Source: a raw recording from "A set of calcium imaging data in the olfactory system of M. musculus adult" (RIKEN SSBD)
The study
The collection uses in vivo two-photon GCaMP imaging of sensory neurons, their axon terminals in glomeruli, and mitral/tufted cells, comparing activity during nasal airflow and during odors at several dilutions.

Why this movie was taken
It is one trial of a concentration series that includes blanks and other dilutions. A tracheotomized mouse receives artificial sniffing, one cycle per 0.6 s (inferred). The signal is GCaMP3 (brighter when calcium rises) in olfactory bulb mitral/tufted cells, probably their dendrites in glomeruli (inferred). The odor is a mixture containing benzaldehyde, 1:300 (read from the file label; proportions unknown). Both panels show the same 509 x 24 µm strip, 0.66 µm per pixel. Top: gray fluorescence, lightly smoothed. Bottom: dF/F against the mean of 48-53 s, 4 µm blur: black no change, red +30%, yellow +80%, white +150% or more, blue -25%, cyan -50%. 207 frames, 0.106 s apart, each the mean of 3 scans, cover 48.0-69.8 s of a 73 s recording. Odor onset was not recorded; about 55 s is inferred from other trials in the series. There is no motion or bleaching correction, and detector offset is not subtracted. The trial was not chosen for what it shows.

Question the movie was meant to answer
Does fluorescence along this strip change around the presumed odor time, and if so where, when and in which direction?

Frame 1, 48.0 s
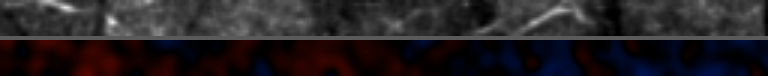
The strip crosses the olfactory bulb of a mouse, where mitral and tufted cells receive smell input. Each cell typically sends one apical dendrite into a single glomerulus, where its tuft meets the axon terminals of sensory neurons that share one odorant receptor. Glutamate from those terminals depolarizes the tuft, calcium enters and GCaMP3 brightens, while periglomerular and granule cell inhibition can pull other cells below their resting activity. The patches of fine-textured neuropil are probably glomerular tufts, the thin bright processes probably dendrites, and the dark gaps between them vessels or unlabelled cells.

Artificial sniffing drives air through the nose every 0.6 s, and in other work airflow alone activates some sensory neurons, so the cells need not be silent before odor. The trial asks which patches the benzaldehyde-containing mixture will excite or suppress.

About 7 s before the presumed odor, the cells are near baseline. Calcium signal sits slightly above its own 48–53 s mean over much of one half of the strip and slightly below it over much of the other, without a strong focus in any one patch. Such weak, broad offsets could be sniff-linked or spontaneous activity, but noise, slow drift or slight tissue movement would look the same in one frame.

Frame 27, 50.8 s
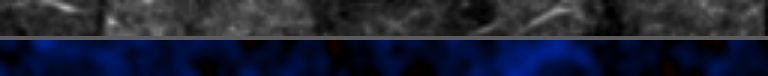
The mitral and tufted cells remain at their pre-odor baseline, and their calcium signal rises and falls together with the artificial sniff. Every patch of the strip peaks near 48.1, 48.7, 49.3, 49.9 and 50.5 s and dips between, a 0.6 s cycle of about 4–7% each way, and the present low is simply one trough of it. No glomerular tuft has begun a response of its own, so the one-half-high, one-half-low split at 48.0 s should not be read as two differently active groups of glomeruli.

Airflow probably drives this rhythm by exciting sensory axons at each sniff. GCaMP3 can follow it, because it releases calcium at about 5 per second at body temperature, a half-time near 0.13 s (PMC4630588). The tissue hardly moves sideways, by only about 0.1 µm, although movement in depth cannot be measured here, and so equal a rhythm across unrelated patches could include some. The present dip is deepest, about 9%, around the bright, bent dendrite, but it belongs to the same cycle and is not evidence of inhibition.

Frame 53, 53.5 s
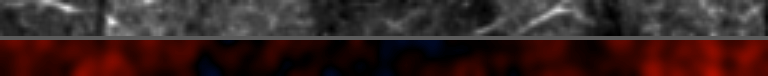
The mitral and tufted cells keep cycling together with the 0.6 s sniff, and one patch now rides slightly higher than before. Signal peaks along most of the strip near 51.1, 51.7, 52.3, 52.9 and 53.5 s and falls below its mean between each peak, so the present rise is the crest of another cycle. The bent dendrite shares every crest and trough, which supports the earlier view that it was not being inhibited.

The crest is uneven at 53.5 s. The neuropil at one end of the strip, beyond the dark gap next to the bent dendrite, reaches about 12%, against about 4–9% at its last two crests, while the tissue around the bright spot near the opposite end reaches 8–9%, no more than usual, and the middle stays near baseline. The end patch therefore carries a small slow rise under its rhythm, from extra airflow-driven or spontaneous glutamate release, or from slow focus drift. An odor response would come about 1.5 s early, though onset is only inferred. Persistence in the end patch while its neighbours fall back would favour real tuft excitation.

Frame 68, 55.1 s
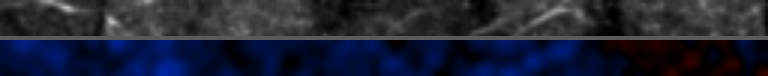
The mitral and tufted cells show no clear odor response by 55.1 s, the presumed onset, and are in a trough of their sniff cycle. Common crests near 53.5, 54.1 and 54.7 s alternate with troughs near 53.8 and 54.4 s, continuing the 0.6 s rhythm. The same in-phase rhythm, of similar size, runs through a blank trial along this strip, so it reflects the artificial sniff rather than the odor. Airflow-driven glutamate release probably contributes, since GCaMP3 is fast enough to follow each cycle. Airflow-locked movement in depth, or a blood-flow change, remains possible because every patch moves together.

The neuropil around the bent dendrite has one unusually large crest, about 18% at 54.1 s, but is back at baseline by 54.4 s, so it shows no lasting excitation; it fits a stronger airflow-driven or spontaneous burst. The end patch beyond the dark gap also falls back after each crest, which weakens the hint of sustained tuft excitation. It still crests at 10–11% and averages about 5% above its mean, possibly from slightly greater input or slow focus drift.

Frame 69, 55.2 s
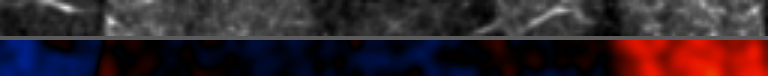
The tuft beyond the dark gap next to the bent dendrite has probably begun an odor response. Its calcium signal jumps from near its mean to roughly 25% above it within one 0.1 s frame, beyond any of its earlier swings. The rise fills the whole patch, tracking no single bright process, and stops sharply at the gap, while the neighbouring neuropil and bent dendrite only return to baseline. A focus shift would hardly brighten one patch this strongly and evenly, so calcium entry into one glomerulus's tuft fits better, probably driven by glutamate from sensory axons whose shared receptor binds the mixture.

The timing matches the inferred onset, and so abrupt a start suggests that an odor-laden sniff arrived, though an airflow-driven burst remains possible until the rise persists. The opposite end, past the bright spot, stays below its mean, but it was already low at 55.1 s, so inhibition cannot yet be claimed.

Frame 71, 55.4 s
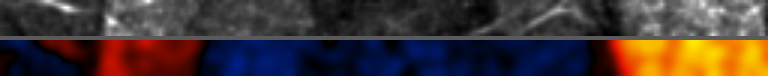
The mixture now probably excites two glomeruli, the second starting about 0.1 s after the first. In the tuft beyond the dark gap, GCaMP3 signal climbs from about 25% to about 56% above its mean by 55.3 s, then to about 62% by 55.4 s, so calcium entry persists and a brief focus shift becomes unlikely. The neuropil beside the bright spot, near baseline at 55.2 s, steps up to roughly 15% by 55.3 s and holds, most strongly next to the bright spot.

This second patch ends abruptly inside otherwise continuous neuropil and spans about 65 µm, as expected for one glomerulus whose tufts share one receptor's input. Its smaller, later rise could reflect weaker receptor binding, slower sensory input or stronger local inhibition.

The tufts between them, including the neuropil around the bent dendrite, drift about 5–8% below their mean. Lateral inhibition is possible, but the troughs of the earlier sniff cycle were as deep. The opposite end has recovered to its mean, which weakens any case for inhibition there.

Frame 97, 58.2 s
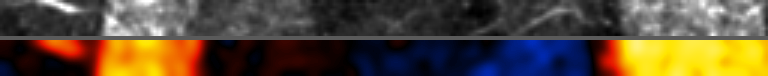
The odor response is now sustained in two glomeruli, and their tufts pulse strongly with each sniff. In both, GCaMP3 signal swings about 15–18% each way every 0.6 s, more than twice the pre-odor rhythm, with crests that coincide within a few hundredths of a second. Each odor-laden sniff therefore probably renews glutamate release, and calcium sums between sniffs. In the tuft beyond the dark gap crests reach nearly 100% above the mean by 56.5 s and slip to about 86% by 58.2 s, an early sign of adaptation, while the bright-spot tuft builds from about 43% to 60%.

A thin dendrite beyond the bright-spot tuft climbs to about 35% by 58 s while most of its surroundings rise only slightly. It may belong to a mitral or tufted cell of the excited bright-spot glomerulus.

The tissue between the responders drops first. The patch around the bent dendrite falls to 15–18% below its mean by 56.3 s and averages about 10% below at 58 s, and its sniff rhythm halves. The patch beside it falls about 7% and almost loses its rhythm. Suppression of airflow-driven firing explains both better than focus drift. Lateral inhibition is one cause; weaker sensory glutamate is another, since mitral/tufted suppression usually accompanies reduced glutamate (PMC8059884). The patch next to the bright-spot tuft dips to about 15% below by 55.7 s, then passes baseline near 57.2 s and crests about 12% above it at 57.9 s, probably a delayed excitation.

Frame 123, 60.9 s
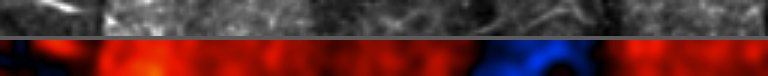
The two strongly excited glomeruli now diverge: one adapts while the other holds, and the tufts between them join in. In the tuft beyond the dark gap, GCaMP3 signal averaged over a sniff falls steadily from about 70% above its mean to about 30–35%, with crests dropping from 86% to 56% and a trough near 20% at 60.9 s. The bright-spot tuft stays near 50%, cresting at 60–64% on every sniff up to 60.6 s, so its low value at 60.9 s is an ordinary trough. Odor must still be arriving, and the decline in the first tuft probably reflects adaptation of its sensory axons or inhibition within its own glomerulus. The thin dendrite stays at about 26–39%, pulsing with the bright-spot tuft.

The patch beside the bright-spot tuft averages about 16–20%, with crests of 23–24% that come about 0.2 s after those of the responding tufts. The next patch passes baseline near 58.9 s and reaches about 16% by 60.9 s. Both rise gradually over several sniffs, so slower or facilitating sensory input is likely; relief from inhibition is possible.

The bent dendrite's patch averages 7–9% below its mean with a weakened rhythm, so its suppression continues and is now local to it.

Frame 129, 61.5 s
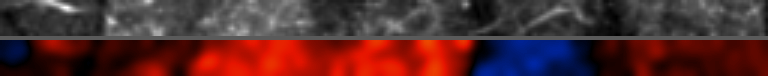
The odor-driven pattern changes across the whole strip within about half a second, as if odor delivery has just ended. The tuft beyond the dark gap gives one more sniff pulse, from about 17% above its mean at 61.0 s to 38% at 61.2 s, then falls to about 10%. The bright-spot tuft crests at only about 41% near 61.1 s, well short of its usual 60%, and drops to 9%, below every trough since its response was established. The thin dendrite holds near 35% until 61.4 s and then fades to about 15%. GCaMP3 unloads calcium quickly enough for such falls, so no tissue movement is needed to explain them.

The two intermediate patches go the other way. Already raised, they step up from 61.2 s to about 27–33% and hold near 28% as the early tufts collapse. Such opposite changes on the same tissue argue for neural activity: release from inhibition as the strong tufts stop firing would fit, and continuing sensory input is possible.

The bent dendrite's patch returns to baseline at 61.2 s for the first time since 55.4 s, then dips about 10% below by 61.5 s. A stronger sniff rhythm may be coming back there as its suppression lifts.

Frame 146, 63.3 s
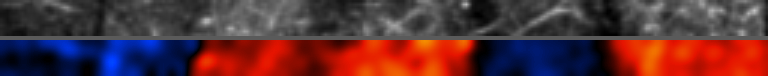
The odor response ends in both early glomeruli, and they then part ways. The bright-spot tuft passes its mean at 61.8 s and sinks to about 10% below by 63.3 s, 20–23% at the bright spot, while the thin dendrite falls to about 15% below. The tuft also almost loses its sniff rhythm, to about 1% each way, while neighbouring patches keep 6–9%. Suppressed firing after strong excitation explains this loss of pulsing better than focus drift, since the bent dendrite, equally thin and bright, does not dim.

The tuft beyond the dark gap returns to baseline at about 61.8–62.0 s, then starts a new excitation in growing pulses, about 6% at 62.2 s, 19% at 62.8 s and 33% at 63.3 s. Its pulses now crest about 0.3 s away from those of every other patch, almost half a sniff, although all crested together before odor. Activity in this glomerulus has therefore shifted to another phase of the sniff.

The intermediate tufts are now the most excited. The one next to the bright-spot tuft peaks near 47% at 61.9 s and then averages about 30%, while the farther one peaks near 50% at 63.0 s. The bent dendrite's patch recovers its full rhythm around a near-baseline mean, so its suppression lasted about as long as the early response.

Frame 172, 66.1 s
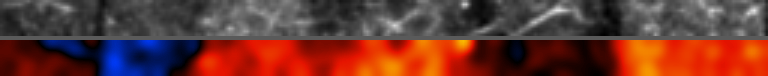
The tuft beyond the dark gap enters a strong second phase of excitation while the bright-spot tuft stays depressed, so these two early responders now behave in opposite ways. In the end tuft, sniff-averaged GCaMP3 signal climbs from about 20% above its mean to nearly 50%, with crests near 40% at 64.0 s and 58% at 65.8 s, higher beside the gap, and a trough of about 41% at 66.1 s. Release from inhibition, an off-response or renewed sensory input could explain this. Its pulses stay about half a sniff out of step with the rest of the strip.

The bright-spot tuft averages 12–14% below its mean, 20–24% at the bright spot, with almost no sniff rhythm, and its thin dendrite also stays below its mean. Tissue on both sides pulses normally, and the bent dendrite brightens slightly, so reduced firing confined to related cells is likely. A local focus change is harder to reconcile with the lost rhythm.

The farther intermediate tuft holds near 35–40%, while the nearer one wanes from about 27% to 18%. The bent dendrite's patch and the opposite end average near baseline or slightly above and pulse together. The alternation with the end tuft is more likely a difference in sniff timing between glomeruli than tissue tilt, because it began only with the new excitation and the tissue moves sideways by less than a micrometre.

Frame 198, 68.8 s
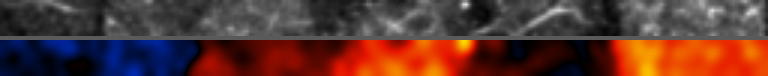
The mitral and tufted cells settle into a steady late pattern that differs from the initial odor response. In the tuft beyond the dark gap, sniff-averaged GCaMP3 signal levels off at about 48% above its mean, cresting at 54–57%, or 62–68% beside the gap, and dipping to about 40%. This second phase has lasted several seconds with a sharp border, so continuing calcium entry is likely, whether from sensory input or an off-response. It still crests about half a sniff away from the other tufts.

The farther intermediate tuft stays excited at about 33–38%, and the one next to the bright-spot tuft levels off near 15–18%. The bright-spot tuft recovers partly: it averages about 12% below its mean at 66.5 s and 7% below at 68.5 s, and its bright spot rises from about 20% to 10–12% below. Its sniff rhythm begins to return as well, and the thin dendrite comes back toward its mean. Rising level and returning rhythm together fit firing that is slowly recovering from suppression.

The bent dendrite's patch pulses with each sniff, cresting at 11–20%, highest at 68.4 s, and falling to baseline in between. Its average is only about 5–10% above its mean, so these crests are its ordinary airflow rhythm rather than a new odor response.

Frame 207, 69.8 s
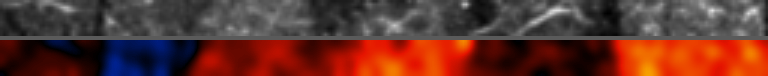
The mitral and tufted cells hold their late pattern to the end of the movie, with no new response and no full return to baseline. In the tuft beyond the dark gap, GCaMP3 signal cycles between about 35% and 50% above its mean, slightly lower than before. The farther intermediate tuft stays near 30–40% and the nearer one near 7–24%, so calcium remains raised in all three. The bright-spot tuft continues to recover, averaging about 6% below its mean and almost reaching it, 1–3% below, on the crests at 69.1 and 69.6 s.

The bent dendrite's patch crests at about 15% at those two times and falls back between them. The intermediate tufts, bright-spot tuft and opposite end crest with it while the end tuft dips, so two groups of glomeruli still follow different phases of the sniff.

Overall, the movie supports fast, sniff-locked excitation of two glomeruli from about 55.2 s and suppression of the bent dendrite's patch until about 61.2 s. Excitation builds more slowly between them, and sustained late activity follows in the end tuft. The bright-spot tuft's later fall is probably suppressed firing, because its sniff rhythm disappeared with it. A blank trial along the same strip shows none of these step changes, so the mixture probably caused them.

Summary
Mitral and tufted cells probably receive odor input here through apical tufts, each glomerulus being fed by sensory axons sharing one receptor. Glutamate from those axons raises tuft calcium, while local interneurons can suppress it. From 48.0 to 55.1 s every patch cycled together by about 4–7% every 0.6 s, the artificial sniff rhythm, which GCaMP3 is fast enough to follow (PMC4630588). At 55.2 s the tuft beyond the dark gap brightened abruptly, and the bright-spot tuft followed about 0.1 s later. Both then pulsed with each sniff, cresting near 100% and 60% above baseline, while the bent dendrite's patch fell about 10–15% and lost half its rhythm. The tuft beyond the gap adapted steadily from about 56.5 s, whereas the bright-spot tuft held until 60.6 s. Of the two patches between them, one rose from about 57 s and the other from about 59 s. Around 61.2 s the early tufts collapsed, the intermediate patches stepped up to about 47–50% and the bent dendrite's patch recovered, probably because odor ended. The bright-spot tuft then fell below baseline and largely lost its rhythm, recovering partly by 69.8 s. The tuft beyond the gap touched baseline near 62 s and rebounded to about 50%, pulsing half a sniff out of step with the rest. Sensory glutamate release, adaptation and inhibition probably shape these time courses, but none was measured directly.

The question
Yes, fluorescence changes at the presumed odor time, in both directions. The frames at 55.1, 55.2 and 55.4 s show two separate patches brightening, and 58.2 s shows them sustained. The frames from 58.2 to 63.3 s show slower increases between them. Decreases are seen in the bent dendrite's patch from about 55.5 to 61.2 s, briefly in the intermediate patches, and in the bright-spot tuft from about 62 s onward (63.3 s), largely recovered by 69.8 s. Other trials along this strip support the mixture as the cause: the blank has the sniff rhythm but no step changes, and 1:100 and 1:900 repeat the two fast responses at about 55.2–55.8 s, the slow intermediate rise and the later fall of the bright-spot tuft. The bent patch's decrease is less certain, because it also drifts down by about 15% late in the blank, though it dips after 55 s in all three other odor trials examined. Onset and offset times remain inferred, and movement in depth was not measured.

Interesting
1. The bright-spot tuft switches from excitation to a decrease lasting several seconds. The low region at 63.3 s has nearly the same borders as the excited region at 58.2 s, and its sniff rhythm drops from about 7% before odor to 1–2% while neighbours keep theirs. This suggests suppressed firing within one glomerulus rather than focus drift (fairly sure). The cause may be inhibition or reduced sensory glutamate, which in other work accompanies most mitral/tufted suppression (PMC8059884); glutamate imaging and local GABA receptor block would separate them.

2. The intermediate tufts respond about 2 and 3.5–4 s late, begin slightly suppressed, and step up just as the early tufts collapse at 61.2 s. Facilitating sensory input could explain the slow rise and release from inhibition the step. Fairly sure of the timing, unsure of the cause; imaging sensory terminals in the same glomeruli would test it.

3. The tuft beyond the gap has a second phase that crests about 0.3 s away from all other tufts, although it crested with them before and during the first response. The same half-sniff shift appears at 1:100 and 1:900, where the second phase starts later at the higher concentration, and not in the blank. Sniff-phase coding of an off-response is therefore more likely than tissue tilt (moderately sure). Recorded valve and airflow times with a structural marker would test it.

